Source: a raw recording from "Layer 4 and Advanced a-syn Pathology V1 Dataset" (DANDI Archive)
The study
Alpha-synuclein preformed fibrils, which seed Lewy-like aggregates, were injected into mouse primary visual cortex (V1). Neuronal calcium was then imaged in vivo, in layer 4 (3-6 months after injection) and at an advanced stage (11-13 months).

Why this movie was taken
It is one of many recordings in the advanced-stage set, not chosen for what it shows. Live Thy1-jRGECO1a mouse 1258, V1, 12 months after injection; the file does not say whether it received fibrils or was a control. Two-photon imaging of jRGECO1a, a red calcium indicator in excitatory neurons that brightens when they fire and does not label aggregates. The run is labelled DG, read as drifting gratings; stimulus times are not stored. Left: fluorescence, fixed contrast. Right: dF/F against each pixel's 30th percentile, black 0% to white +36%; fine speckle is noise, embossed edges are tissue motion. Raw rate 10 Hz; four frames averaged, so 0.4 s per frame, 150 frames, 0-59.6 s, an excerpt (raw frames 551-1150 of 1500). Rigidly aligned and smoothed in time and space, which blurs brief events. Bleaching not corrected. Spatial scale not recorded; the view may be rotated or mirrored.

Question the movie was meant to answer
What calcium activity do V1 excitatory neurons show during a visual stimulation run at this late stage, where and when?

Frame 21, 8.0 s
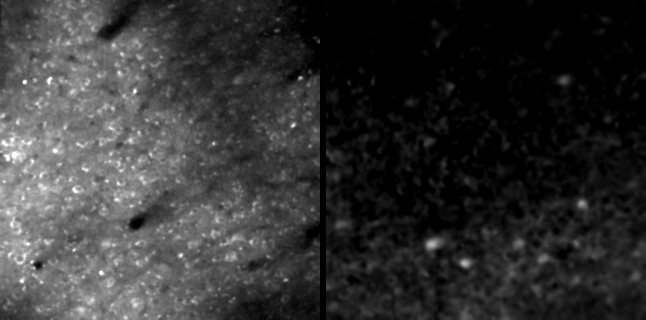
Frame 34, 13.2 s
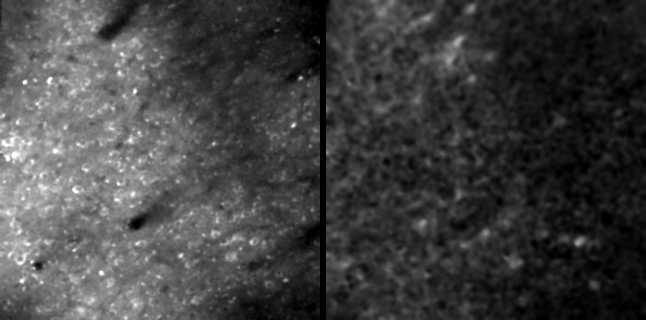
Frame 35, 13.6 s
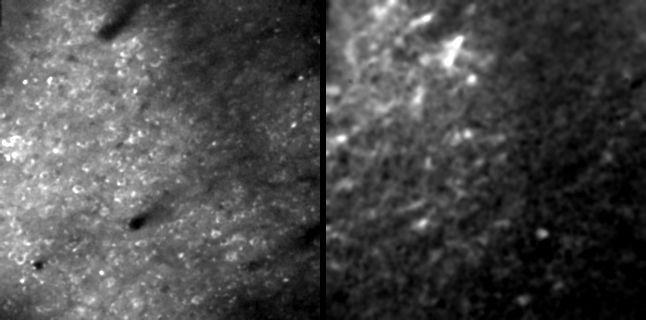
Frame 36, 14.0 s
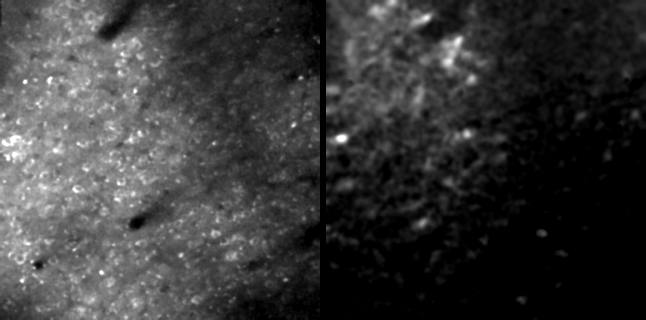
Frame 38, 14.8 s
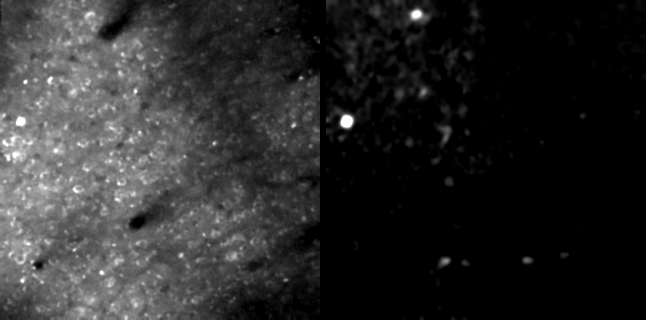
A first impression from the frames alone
A dispersed group of neurons is active together, mostly in cycles without the one-sided rise. Seen: somata at these four sites recur together. All four are up at 22.4 s and 30.4-30.8 s, and again at 42.4 s, when the soma beyond the vessel is weak. Subsets are up at 6.8, 10.0, 11.6, 18.4, 35.6 and 45.6 s. The full events are 8 and 12 s apart and fall about 2 s into the 4 s cycle. The one-sided rises peak in other cycles (about 2.8, 13.6, 26.0, 38.4, 46.4, 58.0 s), apart from the partial event at 45.6 s just before one. In the rise frames shown (13.6, 26.0, 38.0 s) the four sites are not strongly lit. Established: V1 cells with similar tuning are intermixed across the mouse field. Inference: two populations may be recruited in largely alternative cycles, one dispersed and sparse, the other local and tied to neuropil. Different gratings or different brain states could do this. The notes treat these cells individually. The main caution is that these sites lie on the side that sinks below baseline, so weak responses could be hidden.

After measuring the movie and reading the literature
Four scattered visual neurons fire in shared cycles
In one minute of a mouse visual-cortex recording labelled drifting gratings, at least three of four widely spaced neurons lit up together in 5 of 15 four-second cycles, and in none of the 6 cycles when one side of the field brightened; why is untested.

Two tests that a tuning claim needs could not be passed. There is no stimulus log, so responses by grating direction cannot be measured. As a substitute, 94 other neurons were asked whether the cycles in which the group fires look alike; they do not (p=0.21), although the same test does recognise the cycles with the one-sided brightening (p=0.008).

What is seen: four neurons scattered across this V1 field fire together. At least three of the four respond in 5 of 15 four-second cycles, all four in 3. Mean pairwise correlation is 0.49, beyond a shared 4 s rhythm (p<0.0002), and stays at 0.44 without the events used to choose the cells. The group is not sealed: other cells partly join, overlapping quadruples score as well or better, and a selection-corrected count is borderline (6 of 100 shuffles).

The group meets in 0 of 6 cycles with the brightening and 5 of 9 without. The evidence is modest: with cycle order kept, the alignment is the lowest of 15 shifts, the third cell's avoidance is not significant, weak single-cell events fall in or next to brightening cycles, and the group fades after 48 s. The 10-15% sink of the lower-right field is too small to hide the main events of the two strongest cells.

The most likely cause is still ordinary visual drive, about 60%. Single-cell activity carries a 4.0 s line here and in 2 of 4 other grating runs, not in the one spontaneous run. Population similarity returns at 12, 20, 24, 32 and 44 s and is low at 4, 16, 28 and 40 s, as a few gratings in irregular order would give, but the brightening carries much of that, and it is clear only in this movie. Recurrent pairs and repeated patterns also exceed chance in the spontaneous run, so co-activity as such is not special to gratings. Arousal or movement, and a circuit ensemble, remain open.

Averaging and smoothing could merge events within about 1 s but are shared by all movies, so they do not make the beat. The clip is 40% of the run, and the cells could not be followed in other runs.

Grating-recruited groups in mouse V1 are published; the nearest paper opened is PMC11015011. No paper for this dataset was found, and nothing can be tied to fibrils. Interest is low.

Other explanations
1. Arousal or movement selects cycles, paced by the stimulus (about 20%). For: the rise is followed by a 10-15% sink and a smaller global dip; dips occur in the spontaneous run too. Against: shared 4 s phase and lags. Test needed: running, pupil or whisking; none recorded in the file.
2. A circuit ensemble beyond shared tuning, or suppression of the four cells by the rise population (about 12%). For: r 0.48 after removing the mean cycle; recurrent pairs in the spontaneous run; no repeat in the other cells during group cycles. Against: membership is open, (311,252), (293,112), (204,293) partly join. Test needed: the same cells without stimuli; no registration.
3. Chance choice of four from 149 ROIs (about 6%). For: 6 of 100 shuffles. Against: r 0.44 without the picking events.
4. Motion, focus, neuropil, or processing (about 2%). Against: compact somatic transients after ring subtraction. The rise side is less clean: (281,156) and (231,285) go up briefly, then sink.
5. Fibril pathology: untestable, injection status not given.

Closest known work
Nearest: PMC11015011 (opened, passages read): gratings in eight directions recruit co-active groups in mouse V1 L2/3 with heterogeneous spatial distribution, while other neurons are inactivated. Same: groups recurring during a grating run. Differs: known stimuli, hundreds of cells, many trials. Left as new here: only that a similar pattern is visible in one late-stage mouse of unknown injection status.
PMC4974656 (opened, passages): V1 tuning called salt-and-pepper, with weak clustering (length constant about 38 um); would allow scattered co-tuned cells. Differs: measured tuning.
PMC6181368 (opened, passages): the Thy1-jRGECO1a line, V1 responses to gratings in 8 directions. Same indicator and area; no ensemble analysis in the passages read.
PMC8643497 (opened, passages): striatal fibrils raise whisking-related pairwise correlation in S1, not stationary correlation. Different area and seeding; no control here to compare.
PMC8376248 (not opened, abstract only): V1 ensembles, spontaneous and evoked, lasting weeks.

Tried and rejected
Shared 4 s rhythm as the whole explanation: rejected.
Motion: rejected as the main cause.
Sinking baseline hiding responses: rejected for A and B.
Fixed 8-direction sequence (32 s): not favoured, 12, 20 and 44 s are as strong or stronger.
Closed four-cell ensemble: not supported.
Group cycles recognisable from other neurons: not found (p=0.21); the same test did find the rise cycles.
Following the cells in the other runs: failed.
Processing: four-frame averaging, smoothing and the 30th-percentile baseline are shared by all movies, and the spontaneous run shows no 4 s line, so they do not create the beat. They could blur event order within about 1 s and merge nearby events. Rigid alignment leaves local motion. Only raw frames 551-1150 of 1500 were seen; whether the pattern holds over the other 60% is unknown.

